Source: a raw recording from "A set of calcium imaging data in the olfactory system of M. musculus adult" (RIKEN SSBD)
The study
The dataset contains in vivo two-photon GCaMP recordings from sensory neurons, their axon terminals in glomeruli, and mitral/tufted cells, comparing activity during nasal airflow and during odors at several dilutions.

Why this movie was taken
It is one of many trials, a narrow strip scanned fast (about 28 Hz) to follow single sniff cycles. The mouse is tracheotomized, with artificial sniffing, one cycle per 0.6 s (inferred). GCaMP3 reports calcium in mitral/tufted cells (dendrites in glomeruli, inferred). The odor is valeraldehyde 1:100 (inferred from the label) for 12 s; onset at about 55 s is inferred from signal timing in sampled trials, not recorded. Both panels show the same 410 x 24 µm strip (0.66 µm per pixel). Top: fluorescence in gray. Bottom: dF/F against the mean of 48-53 s: black no change, red +30%, yellow +80%, white +150% or more, blue -25%, cyan -50%; blurred by 4 µm, detector offset not subtracted. There are 268 frames, 0.104 s apart, each the mean of 3 scans, covering 48.0-75.8 s of an 81 s recording. There is no motion or bleaching correction, so movement or fading can mimic signal changes.

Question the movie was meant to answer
Does mitral/tufted cell calcium change around the odor exposure, and if so where, when and in which direction, and does it vary with the sniff cycle?

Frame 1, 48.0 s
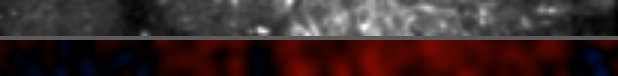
The mitral and tufted cells of the olfactory bulb are the output neurons that carry odor information to the cortex. Each typically sends one apical dendrite into a glomerulus, where sensory axons expressing a single receptor type release glutamate onto it, while periglomerular and other interneurons shape or suppress the drive. GCaMP3 brightens when calcium enters through glutamate receptors and voltage-gated channels, so it follows synaptic drive and spiking, smoothed by its slow decay. In other work, airflow alone excites sensory axons in about half of glomeruli (reviewed in PMC13116878), so artificial sniffing can pace the bulb in clean air. Valeraldehyde will test whether odor adds to, suppresses or re-times that rhythm.

No odor is thought to be present yet, but the network is not silent. The brightly labelled, tangled neuropil, probably dendritic tufts of one or more glomeruli, holds calcium about 10% above its own 48-53 s average, reaching 15% in places. The dimmer neuropil next to it is up about 6%, and the neuropil beyond the dark gap, probably a neighboring glomerulus, sits at its mean. This regional difference suggests that some glomeruli were caught near the high phase of an airflow-driven cycle, although spontaneous activity or slight tissue movement could also explain a single frame.

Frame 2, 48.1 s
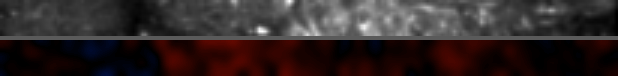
The brightly labelled tufts have lost most of their calcium elevation in one step, falling from about 10% above reference to about 3%, while the dimmer neuropil between them and the dark gap stays about 7% raised. Beyond the gap, the neuropil remains at or just below its mean.

A 0.1 s step is about one-sixth of the inferred sniff cycle, so the mismatch could mean that neighboring glomeruli reach their peaks at different phases of airflow. In other work, mitral and tufted cells lock to different sniff phases, and mitral cells are thought to receive more inhibition in the absence of odor (PMC7378796).

A loss of about 7% of resting fluorescence in 0.1 s is compatible with calcium clearance read by GCaMP3, provided the dendrites hold some standing calcium between pulses for the indicator to lose. Scan noise or slight tissue movement could still contribute, and two frames cannot establish a rhythm.

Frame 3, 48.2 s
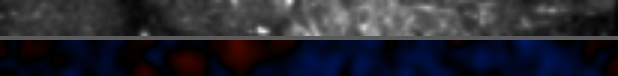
The bright tufts keep losing calcium signal: most now sit about 4% below their 48-53 s mean, after starting about 10% above it 0.2 s earlier. The dimmer neuropil between them and the dark gap lags, having lost its broad elevation but kept a few raised patches. Beyond the gap, the neuropil stays near its mean.

Three successive frames falling the same way favor the high-phase reading of the first frame. They fit the falling limb of a 0.6 s airflow cycle, in which sensory drive wanes and GCaMP3 releases its calcium, with the intermediate region probably trailing in phase. Dropping below the mean need not signify inhibition, because that reference averages peaks and troughs together.

The uneven spread argues against a uniform change in illumination, but slight axial movement of the tissue could still dim one region more than another. A rebound at the cycle's period would support airflow pacing.

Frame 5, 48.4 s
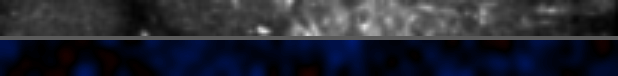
The bright tufts appear to have passed a calcium trough and begun to recover. Their signal fell further, to roughly 10% below the 48-53 s mean at 48.3 s, and by 48.4 s both halves have climbed together to about 3% below it. From the raised first frame, this trough comes about 0.3 s later, half the inferred sniff cycle, as expected if airflow-driven glutamate release wanes and then returns.

The intermediate neuropil has now lost its last raised patches and sits about 4% below its mean just as the tufts recover, which strengthens the idea that it trails in phase, perhaps through slower sensory input or local inhibition. Beyond the gap, patchy values around the mean show no clear rhythm.

The recovery is only partial and small, so axial movement of the tissue, itself possibly cyclic, remains an alternative. A renewed peak near 48.6 s would be the stronger test.

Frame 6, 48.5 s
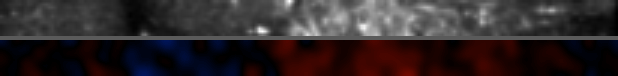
The bright tufts have refilled with calcium almost together, probably because the next pulse of airflow has renewed glutamate release from the sensory axons. The whole region goes from about 3% below its mean to 4-7% above it in one step. That is the rebound the pacing idea called for, about 0.5 s after the raised first frame and so close to the inferred 0.6 s cycle, although one cycle cannot establish a rhythm.

The intermediate neuropil, especially near the dark gap, stays 2-3% below its mean. This opposition is small, but it fits a phase lag, perhaps from later sensory input or local inhibition, and argues against a uniform illumination change. Cyclic tissue movement could still produce it. Beyond the gap, the neuropil shows only weak, patchy elevation.

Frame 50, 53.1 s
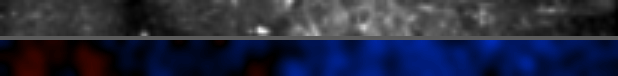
The bulb is still in its pre-odor rhythm, and the bright tufts have simply reached another calcium trough. They rose from about 10% below their 48-53 s mean at 52.5 s to 5-7% above it at 52.8 s, then fell to about 10% below by 53.1 s. Swings of this size have recurred every 0.6 s since 48 s, so net drive and calcium clearance appear balanced, with no sustained suppression or obvious bleaching.

The intermediate neuropil follows with a smaller swing, on average less than 0.1 s behind. Beyond the gap, the neuropil has been almost flat, pulsing by only about 1%, no more than the dark gap itself; it now shows one larger rise, about 6% at 52.9-53.0 s, just after the tufts peak. A single pulse suggests weak or intermittent sniff drive there more than a steady rhythm.

Airflow probably paces the tufts and the intermediate region. Movement is an unlikely cause: the tissue sways sideways by less than about 0.1 µm per cycle, and a bright spot between the two regions, probably autofluorescent, changes by only about 1% while the tufts swing by roughly a fifth. An axial contribution cannot be fully excluded.

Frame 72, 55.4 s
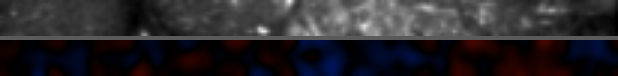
The mitral/tufted cells are still following the airflow rhythm, and no odor response stands out yet, although valeraldehyde is inferred to arrive at about this time. The bright tufts were about 7-10% below their reference at 54.9 s, three 0.6 s cycles after the low at 53.1 s. They rose abruptly by 55.1 s, peaked near 55.2 s at roughly 5-8% above it in the near half and 12% in the far half, and are now back near the mean. That swing is within the range of earlier cycles, so the odor has probably not yet reached the receptors, or these glomeruli respond weakly to it.

The intermediate neuropil was still low at 55.1 s and rose only at 55.2 s, which supports its short phase lag, though cyclic tissue movement remains possible. Beyond the gap, two further small pulses followed the one at 53.0 s, near 53.4 and 54.0 s, and the neuropil then fell flat, changing by no more than about 1% around this last crest, so any clean-air drive there is intermittent.

The far flank stays slightly raised as the center dips. This more likely reflects local timing, perhaps a separate glomerulus, than early odor drive.

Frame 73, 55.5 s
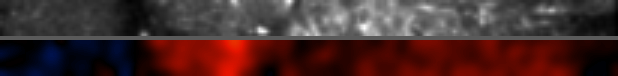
The odor response has probably begun: mitral/tufted dendrites in the intermediate neuropil take up calcium abruptly, going from near their reference to about 20% above it, 30% in places, in one 0.1 s step. The bright tufts climb too, to roughly 6-8% in the near half and 12% in the far half. After their peak near 55.2 s, the airflow rhythm should have put them near a trough now, so this rise breaks the established timing. Valeraldehyde probably recruits sensory axons that clean airflow drives weakly, adding glutamate release to both regions.

The intermediate region, which used to trail the tufts, now responds most strongly, so it is probably a separate glomerulus with better-matched receptors. Beyond the gap, the neuropil is about 2% below its mean, too small a dip to read as odor-evoked inhibition.

The bright landmarks hold their positions, arguing against sideways movement, though an axial shift remains possible. Persistence over the next cycles would confirm odor drive.

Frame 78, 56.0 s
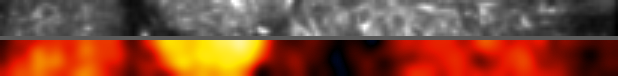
Valeraldehyde now drives the mitral/tufted dendrites strongly, and the response is split by glomerulus. The intermediate neuropil takes up calcium fastest, from about 20% above its reference to 80% by 55.7 s, peaks near 100% at 55.8 s, and has already lost about a quarter of that by 56.0 s. Its sharp border and width of about 60-80 µm fit one glomerulus, whose sensory axons probably carry a receptor well matched to the odor.

The far half of the bright tufts crests at about 36% at 55.8 s and eases to 28%, while the near half reaches about 15% and slips back to 6-10%. That crest falls 0.6 s after the last clean-air one, so odor input is riding on the existing sniff rhythm. My treatment of these tufts as one unit now looks wrong; they probably span at least two glomeruli.

Beyond the gap, the dendrites turn on last, climbing from just below their mean to about 40% and still rising. They start roughly 0.3 s after the intermediate glomerulus, suggesting weaker receptor activation or early inhibition. Steady landmarks and such uneven gains make movement an unlikely main cause.

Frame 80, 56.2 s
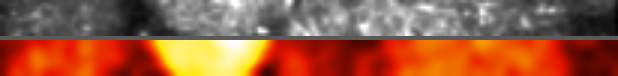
A second sniff of valeraldehyde is probably reaching the bulb, adding calcium on top of what the first left behind. The bright tufts respond first: by 56.1 s their near half goes from around its mean to about 10-25% above it, and their far half begins climbing to roughly 40-50%. The intermediate glomerulus barely changes until 56.2 s, then jumps from about 80-100% to 100-140%. This comes about 0.6 s after the first odor rise, so the odor has probably raised the gain of sniff-driven input without abolishing its rhythm, with GCaMP3's slow decay helping the pulses sum.

The tufts again lead the intermediate glomerulus, as in clean air. Their near half is therefore still sniff-driven despite its weak odor gain.

Beyond the gap, the dendrites plateau and ease slightly, probably awaiting their later pulse; their rise at 56.0 s was already near its end. The opposite changes across the gap argue against axial movement as the main cause.

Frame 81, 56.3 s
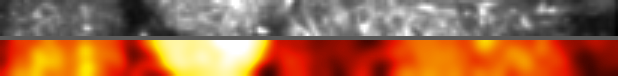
The dendrites beyond the gap now receive the second odor pulse they appeared to be waiting for. Calcium there jumps from about 36% above reference to 56%, 75% in places, in one step, while the intermediate glomerulus, which jumped at 56.2 s, rises only a little further, to about 120% and near 150% in its brightest part. The near half of the tufts, first to respond, has stopped rising and holds its crest at about 20-24%.

Calcium therefore starts to rise in sequence across the strip: tufts at 56.1 s, intermediate glomerulus at 56.2 s, beyond the gap at 56.3 s. The last region again starts about 0.2 s after the tufts, similar within sampling to its delay on the first odor sniff, but on that sniff it gained less than half of what the intermediate glomerulus did. Odor building up at its receptors probably explains its weaker first response better than fixed inhibition does.

The rise beyond the gap is uneven, strongest in two patches, perhaps separate dendritic branches or small glomerular compartments. The far tufts gain slightly, to about 50%. Such staggered gains are hard to explain by movement alone.

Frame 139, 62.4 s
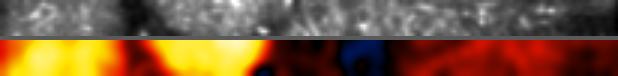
Six seconds into the inferred odor exposure, the glomeruli have swapped ranks, and each still follows the sniff cycle. Dendrites beyond the gap needed only the second odor sniff to fill: calcium reached about 114% above reference by 56.6 s, then cycled between roughly 90 and 120% until about 62 s, and is now slipping to 80-106%. The strongest signal lies on a ring-shaped profile, probably a tufted or other juxtaglomerular cell body with a GCaMP-free nucleus. My suggestion of weak receptor matching now looks wrong.

The intermediate glomerulus has eased from cycling at about 80-120% to 54-92%. The far tufts have fallen from crests near 50% to 2-22%, through receptor adaptation, inhibition or both. The near half keeps its full sniff swing of nearly 20 points, but a patch about 30 µm wide has slid downward as a whole, from about 10% above to 5% below reference on average, hinting at loss of tonic drive or lateral inhibition. The tissue has also crept sideways by roughly 0.5 µm, so drift or bleaching could contribute.

The near tufts rise at 62.1 s and the intermediate glomerulus at 62.2 s. Beyond the gap, calcium crests near 62.0 s and falls as the intermediate glomerulus refills. It has run this way, about 0.4 s behind the tufts or 0.2 s ahead of their next crest, since about 57 s.

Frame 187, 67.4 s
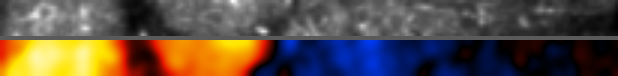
Late in the inferred odor exposure, odor drive persists in two glomeruli but has mostly faded in the tufts. Beyond the gap, the calcium level has not been steady: crests sank from about 106% above reference to 85-87% and troughs from 80% to 57% by about 65 s, and both have since partly recovered, to about 99% and 65%. The sniff swing itself kept its size, nearly 30 points, throughout, so a tonic component sagged and returned while each pulse stayed intact. Receptor adaptation offset by continuing input, or a shift in local inhibition, could do this. The intermediate glomerulus swings between about 44-50% and 82-87%, slightly lower than before.

The far tufts now range from just below reference to about 17%, close to their clean-air swing, so most of their odor gain is probably lost to adaptation or inhibition. The patch in the near half averages 5-8% below reference, and parts of it stay below even at the crest, which fits lateral inhibition, bleaching or drift.

Each sniff moves through in order: tufts rise at 66.9 s, the intermediate glomerulus peaks at 67.1 s, and the dendrites beyond the gap refill by 67.4 s. That last lag remains about 0.4 s, almost unchanged through this period, and in a 0.6 s cycle it could equally be a 0.2 s phase lead. No odor-offset decay is visible beyond the gap yet.

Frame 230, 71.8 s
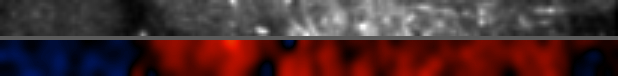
The odor drive was withdrawn near 67.5 s, as expected for a 12 s exposure, and the two glomeruli respond to its loss differently. The intermediate one misses its next refill and empties from about 80% above reference at 67.1 s to 5% by 68.1 s, with a time constant near 0.3 s, so GCaMP3 was not holding calcium up. It then comes back: a 21% pulse at 68.4 s, a small one at 68.8 s, then sniff-locked crests of 46-50% at 69.0-69.6 s that shrink to about 39% by 71.4 s. The tufts kept cycling every 0.6 s through the gap, so sniffing did not stop. Lingering odor fading smoothly would not by itself produce a near-complete fall and regrowth; release from inhibition, recovery of adapted sensory axons as concentration falls, or recurrent excitation could.

Beyond the gap, dendrites step down over shrinking sniff pulses, from 99% at 67.4 s through 59% and 34% crests to reference by 70.3 s, and are now about 5% below it with almost no rhythm. The slight deficit may be after-suppression.

The tufts swing from about 8% below to 13-20% above reference, roughly as in clean air. The depressed patch in their near half again crests above reference from 68.2 s, about 13% by 68.8 s. Recovery within two sniffs of odor loss makes bleaching an unlikely cause and favors odor-linked loss of drive or inhibition; the sideways drift did not reverse, though axial movement remains possible.

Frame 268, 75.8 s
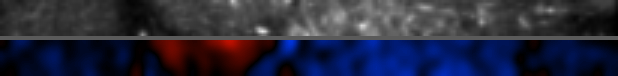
The bulb is returning to its clean-air rhythm, but not every glomerulus has recovered. The bright tufts complete an ordinary sniff cycle: calcium rises from about 7-13% below reference at 75.2 s to about 10% above at 75.5 s, then falls back by 75.8 s. Airflow-driven input therefore appears intact there, with little lasting odor gain or bleaching.

The intermediate glomerulus bottoms out at 75.4 s and crests at 75.6 s, again just over 0.1 s behind the tufts. Its post-odor pulses have shrunk steadily, from crests near 37% at 72.0-72.5 s to 18% above reference at 75.6 s, with troughs near 5%, so whatever revived it after the odor, perhaps traces of odor or recurrent excitation, is fading while sniff input continues. Its swing is still about twice its clean-air size.

Beyond the gap, dendrites stay about 5% below reference with no clear rhythm. They pulsed only faintly before odor, so the loss of rhythm is weak evidence; adapted sensory axons or lasting inhibition may contribute. The deficit has barely changed over 4 s. The roughly 0.9 µm sideways drift that built up during the odor has also stayed constant, so a small shift in the sampled tissue could explain part of the deficit.

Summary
Sensory axons drive mitral/tufted dendrites separately in each glomerulus. Airflow probably paces this input, while receptor matching and local inhibition set its gain and timing. Before odor, the bright tufts cycled about 8-10% either side of reference every 0.6 s. The intermediate glomerulus followed less than 0.1 s later at half that size, and dendrites beyond the gap pulsed only faintly and intermittently.

At 55.5 s the intermediate glomerulus took up calcium, reaching about 120% by 56.3 s before easing to a lower, cycling level. Dendrites beyond the gap joined at about 55.8 s and filled on the second odor sniff, by 56.6 s. The far tufts responded, crested near 50%, and faded, and part of the near half dipped below reference.

At about 67.5 s odor drive stopped. The intermediate glomerulus emptied to about 5% by 68.1 s, then rebounded in sniff-locked pulses up to 50% that were still fading at 75.8 s. Beyond the gap, calcium stepped down to reference by 70.3 s and settled about 5% below it.

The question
Largely yes. Calcium rose from 55.5 s in two glomeruli, strongly and throughout the inferred exposure, and more transiently in the far tufts. One near-tuft patch slid about 5-8% below its reference (62-67 s). Tissue drift could mimic so small a decrease, but the patch recovered within two sniffs of odor loss while the sideways drift did not reverse.

Sniff modulation at 0.6 s is clear in the tufts throughout, and in the intermediate glomerulus before, during and after odor. Beyond the gap it is strong only during odor, about 15% either side of its level and roughly 0.4 s behind the tufts (or 0.2 s ahead of their next crest). Its clean-air rhythm, about 1%, is no larger than in the dark gap.

The answer is partial for cause and phase: odor and sniff times were not recorded and this is one trial. Sideways sway at the sniff rate is below about 0.1 µm and a probably autofluorescent spot barely changes, so movement is an unlikely main source of the swings, though axial shifts were not measured directly.

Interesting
1. The intermediate glomerulus nearly empties after the odor and then revives for at least 7 s, although sniffing continues. Three other valeraldehyde trials of the same field show the same fall and a smaller return. Confident it happens, not why: release from inhibition, sensory axons recovering as residual odor thins, or recurrent excitation. Record axon and dendrite calcium together, log odor concentration at the nose, vary dose, and block GABA receptors.

2. Beyond the gap, crests and troughs sag together from about 62 to 65 s and partly recover by 67.4 s, while the sniff swing keeps its size. A tonic component seems to change separately from the sniff pulses. Confident it happens in this trial, unsure why; image glutamate there with logged airflow.

3. The near-tuft patch keeps its full sniff swing while its mean level falls during odor, which suggests loss of tonic drive or lateral inhibition that spares the airflow pulse. Low-to-moderate confidence: the dip is weaker in two of the three other trials and absent in one. In other work, suppressed mitral/tufted calcium nearly always accompanied reduced glutamate input (PMC8059884), so reduced sensory input should be tested first, with a calcium-independent reference fluorophore and blank-air trials.

